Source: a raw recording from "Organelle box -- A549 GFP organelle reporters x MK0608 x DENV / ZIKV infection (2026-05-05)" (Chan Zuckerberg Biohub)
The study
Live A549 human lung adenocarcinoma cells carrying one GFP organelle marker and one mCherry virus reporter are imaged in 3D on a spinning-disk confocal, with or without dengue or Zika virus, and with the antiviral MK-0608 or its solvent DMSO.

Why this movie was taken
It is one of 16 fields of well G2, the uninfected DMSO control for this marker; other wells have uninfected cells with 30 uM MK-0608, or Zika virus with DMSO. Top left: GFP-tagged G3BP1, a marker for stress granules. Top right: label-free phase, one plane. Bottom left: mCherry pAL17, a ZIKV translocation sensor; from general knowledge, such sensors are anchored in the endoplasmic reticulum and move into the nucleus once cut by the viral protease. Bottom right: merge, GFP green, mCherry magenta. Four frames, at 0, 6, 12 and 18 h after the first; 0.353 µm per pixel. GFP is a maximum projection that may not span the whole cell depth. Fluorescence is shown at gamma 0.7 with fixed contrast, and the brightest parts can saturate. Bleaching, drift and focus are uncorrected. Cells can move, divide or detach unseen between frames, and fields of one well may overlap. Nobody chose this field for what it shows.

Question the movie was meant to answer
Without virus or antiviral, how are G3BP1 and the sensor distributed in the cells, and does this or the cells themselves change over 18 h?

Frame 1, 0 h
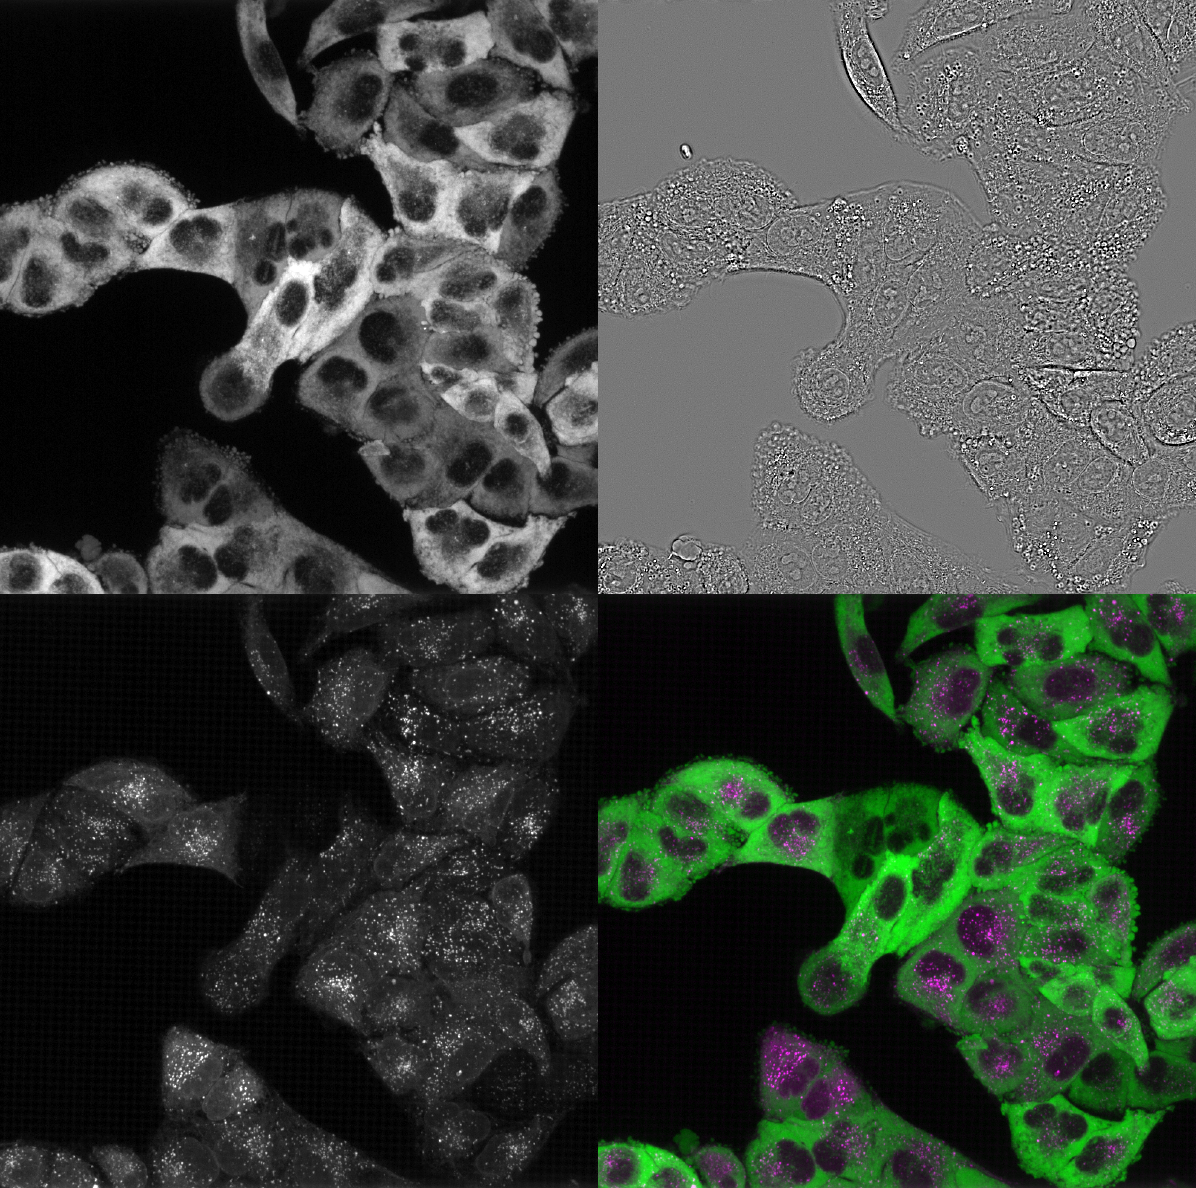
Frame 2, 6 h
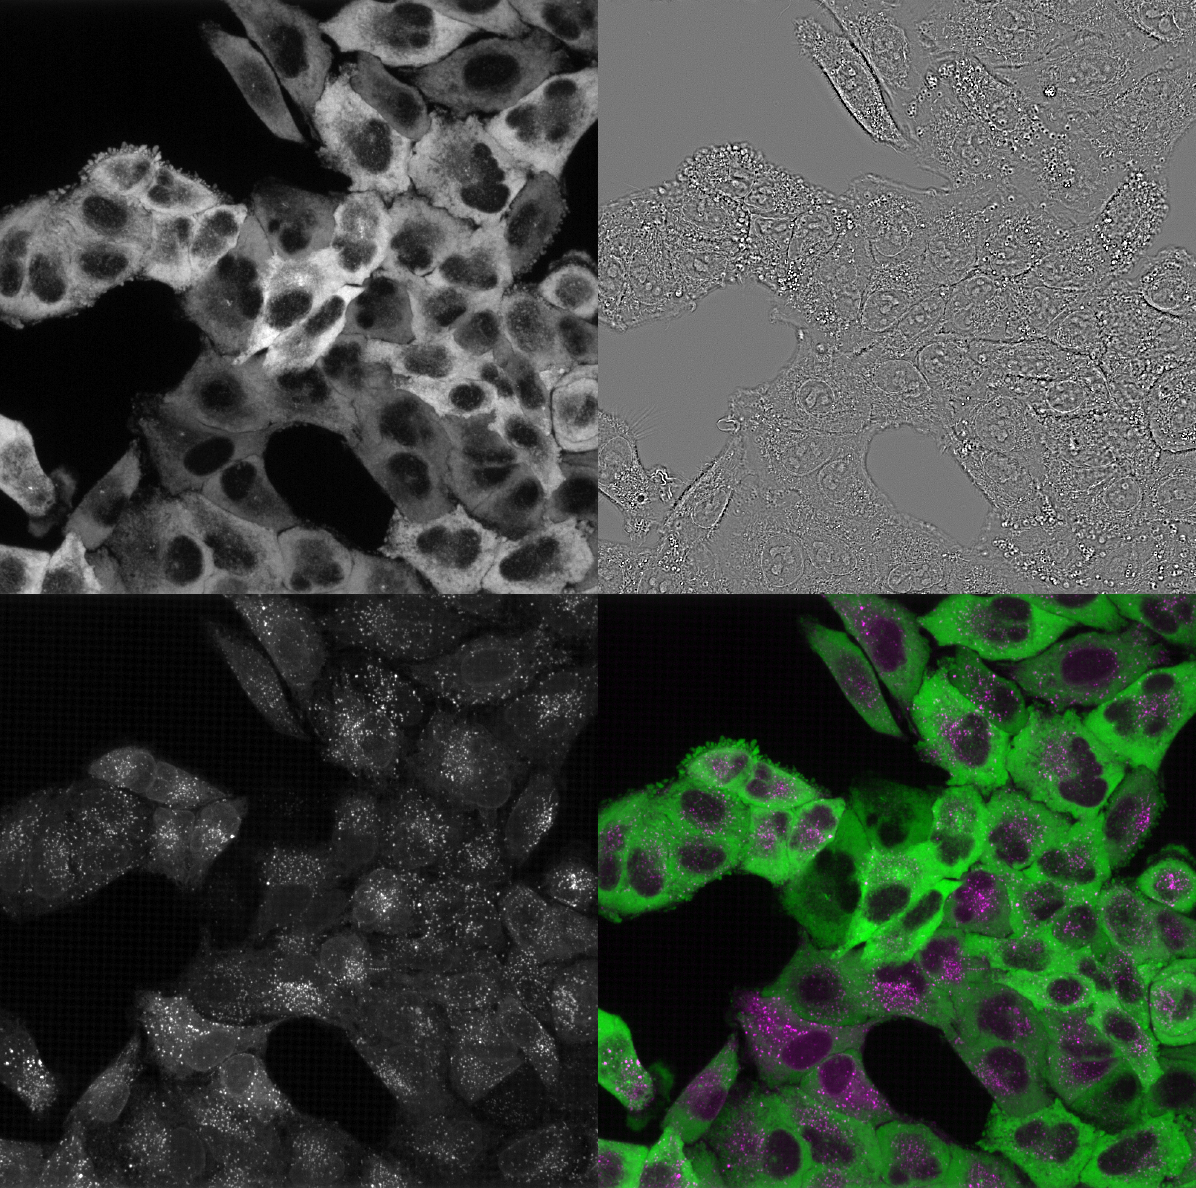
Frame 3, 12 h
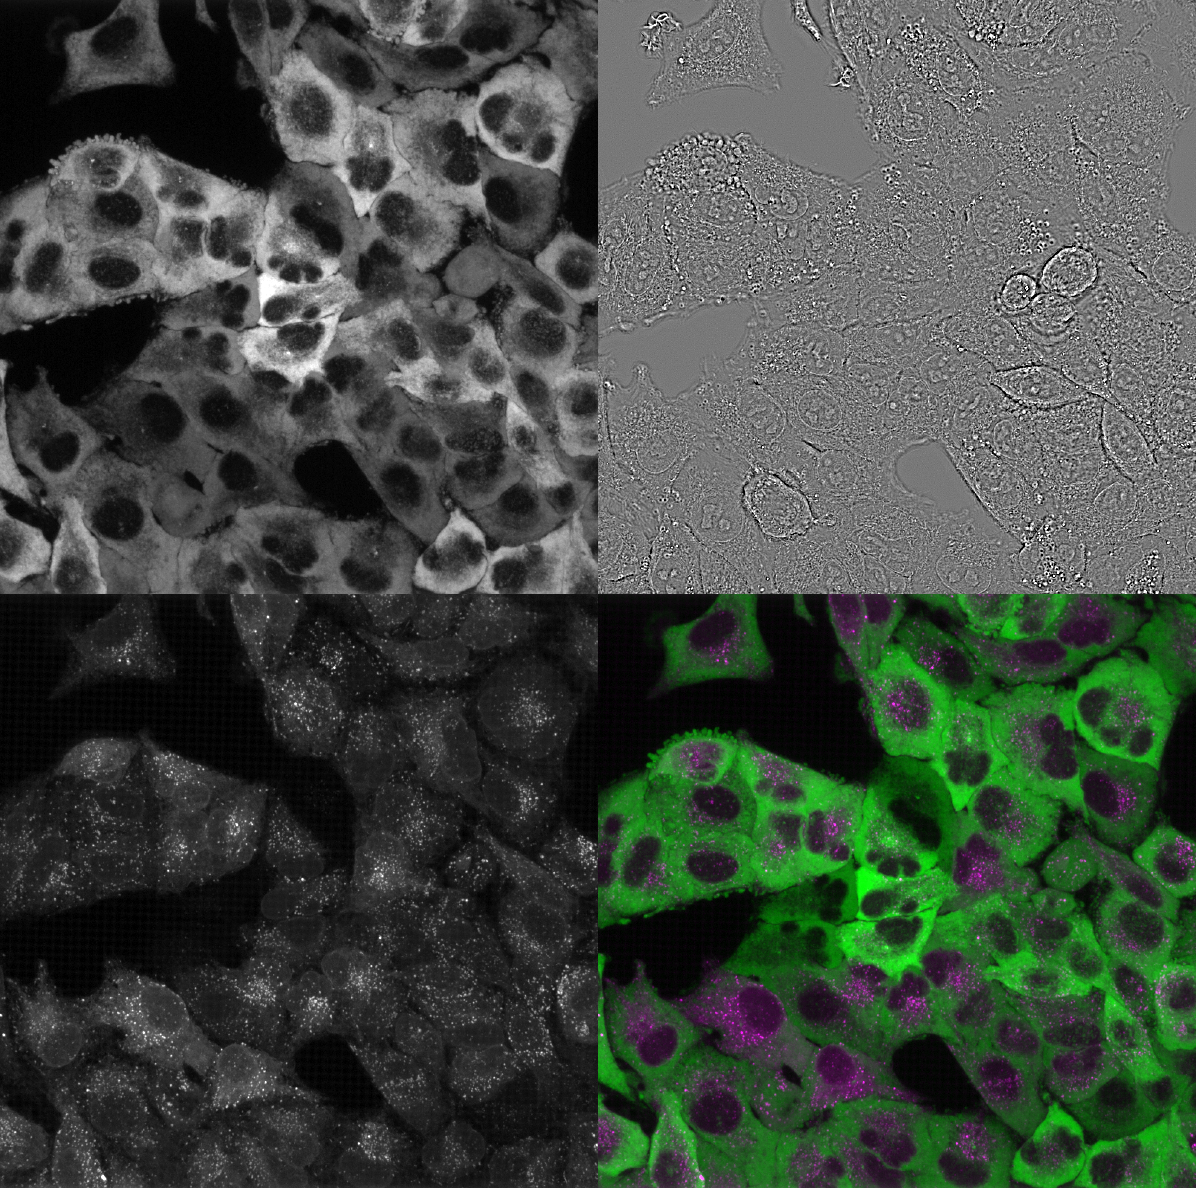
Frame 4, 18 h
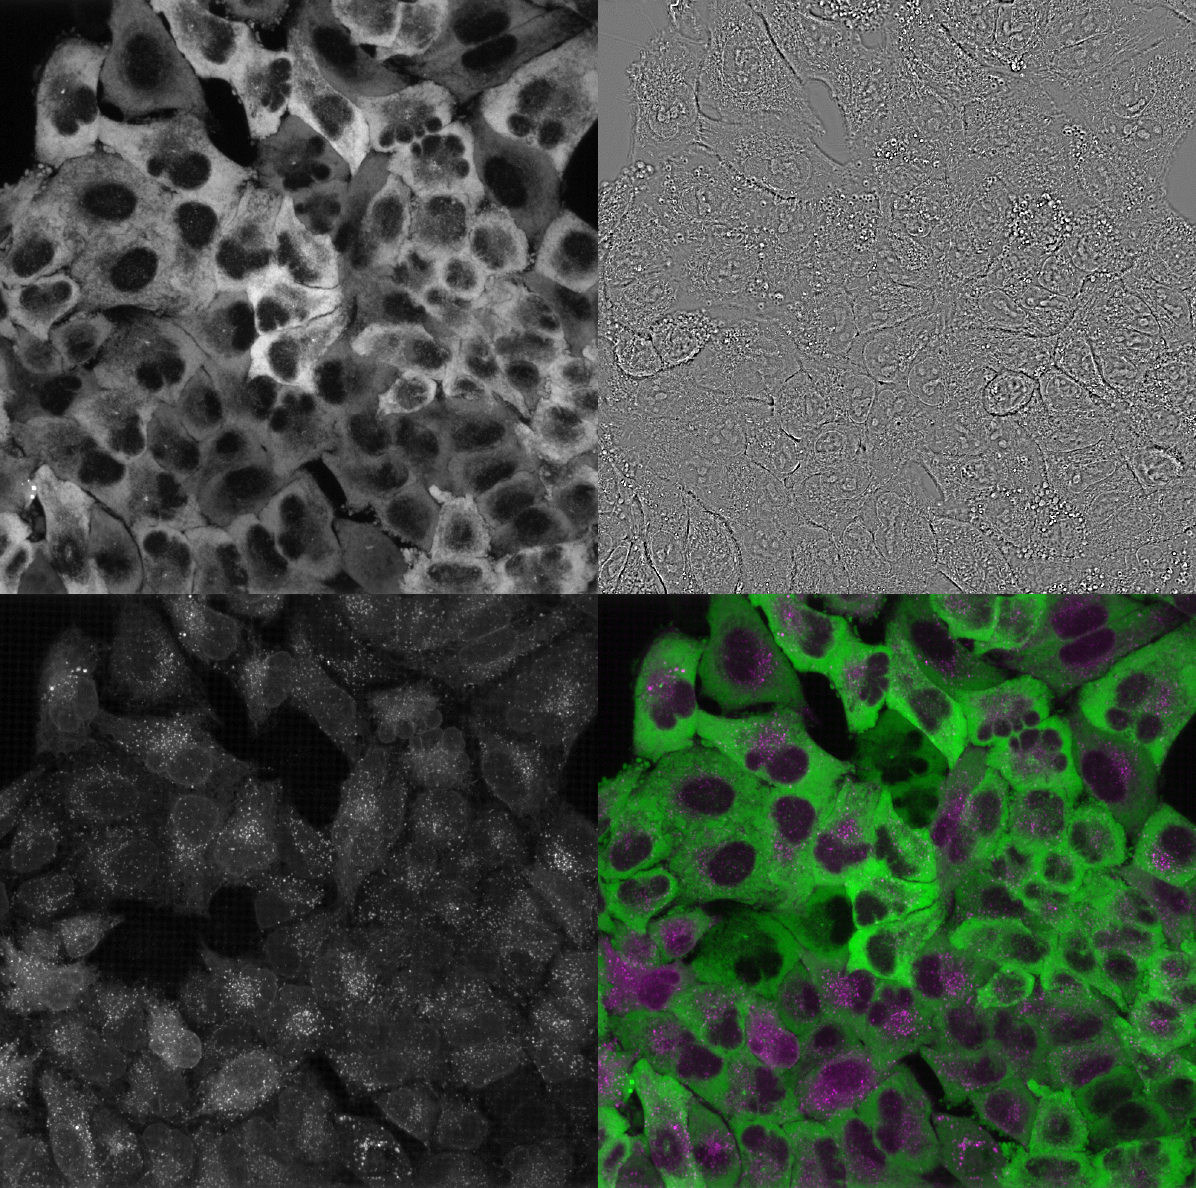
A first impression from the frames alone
Sensor goes from puncta-dominated to diffuse in a few sensor-rich cells without virus. At 6 and 12 h sensor-rich cells here hold many bright puncta. At 18 h a few small cells in the same neighbourhood show strong, fairly even mCherry with few puncta, and one of them has signal over its nucleus as strong as over its cytoplasm. The bright rounded pair at the closed gap is thicker, which can explain its even signal. The other cell has no obvious rounded outline in phase, so thickness explains it less well. Release of reporter from the ER, retention of free reporter after mitosis, or lysosomal clearance of puncta are possible. In an infected well such a cell might be counted as an early positive, so its frequency matters.

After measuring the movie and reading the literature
Uninfected sensor cells: spots fade, nuclei stay unfilled
Without virus, the red sensor's bright spots make up a slowly shrinking share of its signal across whole fields over 18 hours, and the three cells that looked 'diffuse' still have nuclei dimmer than their own cytoplasm, unlike Zika-infected cells whose nuclei fill with red.

The sensor is expected to stay on the ER and enter the nucleus only when viral protease cuts it (general knowledge). Do a few uninfected cells break that rule at 18 h? The tests that would decide it, single z-sections and a cleavage-dead sensor, are not available, so the answer is indirect.

The cells are there: three bright, fairly even objects at 18 h along the lower side of the gap, where sensor-rich cells held bright puncta earlier. Puncta share was 0.22-0.28 in the upper cells at 0-12 h and 0.16-0.17 in the three at 18 h. But a sensor-rich cell nearby was already at 0.16 at 6 h, and all three still hold puncta. Cells cannot be followed surely across 6 h.

The trend is not special to them. In 4 of 4 uninfected movies, from two wells, puncta share falls at every step, from 0.26-0.30 to 0.20-0.23, in sensor-rich areas and elsewhere alike. Main diffuse signal is nearly flat; one movie rises from 14.7 to 16.6. Bleaching, turnover, crowding or dilution could explain the fall; none was tested. Punctum width is steady in this movie (1.50-1.53 px), a weak argument against defocus; it widens slightly in another.

The nuclear claim fails: 0 of 3 nuclei reach their own cytoplasm (A 35-40 against 47-64, B 35-37 against 41-54, the third 32-39 against 44-61). These nuclei are brighter than most, as their cytoplasm is. Projection can place ER above and below a nucleus onto it and produce this appearance. Automatic ratios near 2 for A and B pointed the other way, but those masks include cytoplasm and the ring lay on dim neighbours. A nuclear rim is visible for A in the image but not in ray medians, so I do not lean on it.

The same measures find release where it exists. In 2 of 2 Zika movies nuclei fill smoothly as cytoplasm empties; 51 of 106 masks at 12 and 18 h exceed an N/C of 1.2, against 14 of 454 uninfected masks. All 14 were viewed and none was smoothly filled. Many nuclei were missed by the mask, so low-frequency release is not ruled out.

The nearest known result is FlavER (PMC9640912), whose reporter also stayed out of nuclei in mock cells. Lysosomal and nuclear mCherry are known complications (PMC3931630; PMC13399571). No paper accompanies the dataset. 'Not real' refers to the cell-specific switch and nuclear signal; the general fall of puncta is real in these movies and of technical interest. Scoring infection by nucleus against the same cell's cytoplasm avoids the false positive.

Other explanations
1. Virus-independent cleavage or release, about 4%. For: focal nuclei brighter than other nuclei; no clear rim by rays. Against: 0 of 3 nuclei reach own cytoplasm; cytoplasm is not emptied. A low level of free reporter is untested.
2. Free reporter retained after mitosis, about 5%. For: a rounded cell nearby at 12 h (x180, y500). Against: nuclei unfilled. Lineage cannot be followed at 6 h.
3. Puncta cleared into diffuse signal only in these cells, about 3%. Against: the fall is in sensor-rich and other pixels alike. For: focal diffuse level at 18 h is 45-53 against 37-46 earlier.
4. Rounding or overlap alone, about 3%. A has partial dark borders; B is flat in phase with visible nucleoli. May contribute.
5. Defocus causing the puncta fall in the main movie, not favoured: punctum width 1.50, 1.50, 1.53, 1.52 px (close to the pixel limit, so a weak test). G2_15 widens from 1.54 to 1.62, so slight blur may contribute there. The cruder area measure of a check also rose in G2_15 and G3_1.

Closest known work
PMC9640912 (passages read), the nearest: FlavER, an ER-tethered fluorescent-NLS reporter released by NS2B3, in U2OS cells with DENV, filmed for about 20 h. Same: translocation in infected and not in mock cells; the caption of Figure 7 suggests it shows mock frames and 12 mock traces. Different: cell line, virus, construct; the passages read do not mention puncta.
PMC3931630 (passages read): mCherry can be released from lysosomal fusion proteins. A possible origin of puncta, untested here.
PMC13399571 (passages read): mCherry in nuclei of HeLa and HepG2 cells, linked to autophagosomes and lysosomes. Closest support for virus-free nuclear mCherry; not an ER-anchored sensor.
PMC11203561 (abstract only): ER-to-nucleus sensor for SARS-CoV-2 PLpro.
Left as new: only the rate of the puncta fall for this sensor, of technical interest.

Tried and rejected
N/C by median of a surrounding ring: A 2.04 and B 2.00; rejected because the ring lies on dimmer neighbours and the masks include cytoplasm.
Own-cytoplasm N/C: 14 of 454 uninfected masks above 1.2; 13 viewed in a check and the last in a check. An earlier draft miscounted these as 12.
Ray test: in a check one released-cell centre fell on background and is discarded; the other was flat at 42-47. In a check, five of six bright centres were nucleus-like, with interior falling slowly to a sharp edge and no rim; the sixth fell off quickly like a puncta cluster and is not counted. Since A and the pair also lacked a clear rim by rays, rim is not used as a deciding test.
Saturation: at most 0.16% of masked pixels, most at early times, so the puncta fall may be slightly underestimated.

